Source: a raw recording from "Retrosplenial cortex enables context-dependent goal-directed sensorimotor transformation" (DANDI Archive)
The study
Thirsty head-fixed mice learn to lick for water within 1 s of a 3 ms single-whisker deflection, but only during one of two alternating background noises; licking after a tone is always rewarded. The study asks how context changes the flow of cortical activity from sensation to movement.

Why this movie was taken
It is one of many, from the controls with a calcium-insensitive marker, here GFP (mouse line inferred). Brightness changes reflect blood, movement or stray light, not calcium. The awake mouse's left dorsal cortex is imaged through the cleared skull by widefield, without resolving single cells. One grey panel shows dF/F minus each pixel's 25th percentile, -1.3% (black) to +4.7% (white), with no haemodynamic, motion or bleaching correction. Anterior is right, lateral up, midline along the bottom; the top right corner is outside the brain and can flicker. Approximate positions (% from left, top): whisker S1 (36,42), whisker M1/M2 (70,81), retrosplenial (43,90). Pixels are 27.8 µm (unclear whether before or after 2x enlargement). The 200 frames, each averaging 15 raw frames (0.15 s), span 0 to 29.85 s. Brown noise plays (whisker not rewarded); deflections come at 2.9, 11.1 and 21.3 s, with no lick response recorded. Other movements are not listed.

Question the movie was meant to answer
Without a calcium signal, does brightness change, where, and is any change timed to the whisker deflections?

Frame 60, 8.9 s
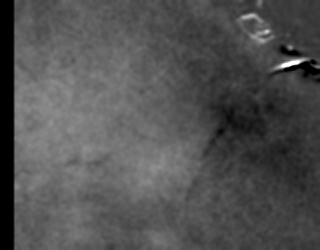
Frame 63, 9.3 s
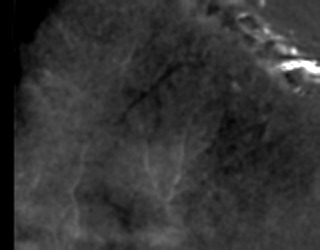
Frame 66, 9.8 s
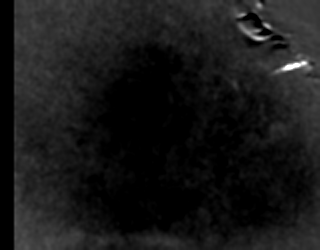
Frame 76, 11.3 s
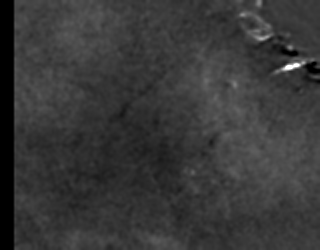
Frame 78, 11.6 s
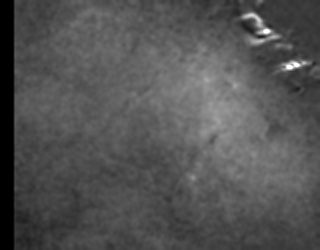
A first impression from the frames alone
One venous tree is bright near the midline and dark further out in the same frame. Seen: at 10.2 s the trunk and first fork are brighter than tissue while a line continuing the anterolateral limb is darker. At 12.8, 22.1 and 29.1 s much more of the tree is bright together. Inference: a uniform defocus or light change would not readily give opposite signs along one vessel. A pressure pulse could empty the segment near the sinus while upstream branches stay full; brain tilt, or a separate vessel overlying the limb, is the alternative.

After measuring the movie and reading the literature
Two-toned brain vein partly made by image movement
In one frame a vein looks bright near the brain's midline and dark further out; a small shift of the picture probably makes the bright part, while the dark part is not fully explained and there is no evidence that blood emptied from one end of the vein.

The tests that would settle this, registration and unaveraged vessel traces, need raw fluorescence I did not have. Both the averaging (0.15 s) and the subtraction of a static percentile could help produce the pattern: a shifted image minus a fixed baseline leaves edges, and averaging hides any travelling wave. Heavy clipping hides frames 66-67, just before.

Seen: the vein tree is two-toned at 10.2 s. Trunk +11.6 and a twig +19.1 are brighter than their flanks, the outer limb is -7.6, and random lines have SD 2.8. Frame 70 repeats it.

Several vessels have a dark upper-left and bright lower-right edge, including one outside the tree, and polarity reverses at the stem in frame 63. Such profiles alone prove little, since random lines are often as lopsided. The stronger test uses a relief pattern from another recording of the same mouse, built without its split frames and scored only outside the tree. All five of five split frames here rank 1-5 of 200 on it, frame 69 first. Fitted only outside the tree and subtracted, it takes the trunk to -0.1. So the bright trunk is well accounted for by whole-field displacement. What moved, mouse or brain, is inferred; the skull-edge proxy does not peak in frame 69.

The dark part is less well explained. After the same subtraction the outer limb is still -4.1, the traced line -5.9, the left limb -7.9, and the right twig +9.7; frame 10's trunk stays +8.8. The tree as a whole is relatively dark early in the clip and brightens later, so ordinary slow blood change is plausible for the limbs, with defocus or uneven motion possible for the twig. I had suspected a dark artery over the limb, but the neighbouring vessel is bright on its axis in this frame.

Repeats: one other movie tested, same mouse, with six split frames; five are its top five relief frames and one, frame 18, ranks 37. Two other mice were only looked at. The claim therefore covers one mouse.

The source paper reports GFP mice lacking sensory-evoked patterns; keyword searches found no motion or blood correction. The nearest paper opened, PMC12119086, already describes blood and movement confounds in GFP imaging. The pressure-pulse reading is not supported, though a small residual split means it is not excluded. The lesson is modest: vessel sign in single uncorrected frames should not be read as filling or emptying.

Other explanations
1) Blood-volume change, in the vein limbs or a nearby vessel: about 50% likely to contribute, 12% as main cause. For: limbs stay dark after cleaning; the tree component is low in early frames including f69 and rises later; a thick vessel beside the outer limb varies independently of the tree (r -0.09 to 0.12). Against: that vessel is bright, not dark, on its axis in f69 (+5.3; +9.1 cleaned), so a dark artery lying on the limb is not shown. Trunk contrast relates only moderately to mean brightness (r -0.40).
2) Defocus, tilt or non-rigid brain motion: about 25% to contribute, 9% as main cause. For: a Laplacian term has weight in the f69 fit; trunk profile is symmetric; residual twig brightness. Against: opposite edges and reversal in f63.
3) Pressure pulse emptying the sinus end: about 4%. For: a residual twig-limb split is allowed. Against: trunk brightness vanishes with a relief fit made outside the tree; same pattern in an unrelated vessel. Travel within 0.15 s is untested.
4) Display clipping or noise: rejected for the f69 trunk and R-B.

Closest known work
PMC12119086 (opened at keywords) is nearest: GFP in awake mouse cortex, two-photon and widefield; brightness follows vessel dilation, body movements move the brain relative to the skull, corrected by x/y registration. Same: calcium-free marker, blood and movement confounds. Differs: no split-sign vein in passages read. What is left as new is only this example of sign depending on branch direction.
PMC9010663 (opened at keywords): review; motion artefacts occur even in head-fixed animals, registration standard. No vein case in passages read.
PMC8608657 (opened at keywords): widefield protocol, cross-session registration and removal of haemodynamic components. No such pattern in passages read.
PMC4181491 (opened, abstract): running constricts most dural vessels while pial vessels dilate. Opposite signs between vessel types, not along one vein.

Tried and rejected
Uniform tree brightening as the account of f69: static tree map explains 0.2-1.9%. Edge profiles as sufficient evidence: rejected, random lines often have high odd fractions. Relief score inside the tree as evidence: partly circular, replaced by the score outside it. Skull-edge movement proxy: not at a peak in f69 (peak near 67), so it does not support movement at that instant. Dark artery over the limb: not shown. Frames 66-68 not interpreted because of clipping.

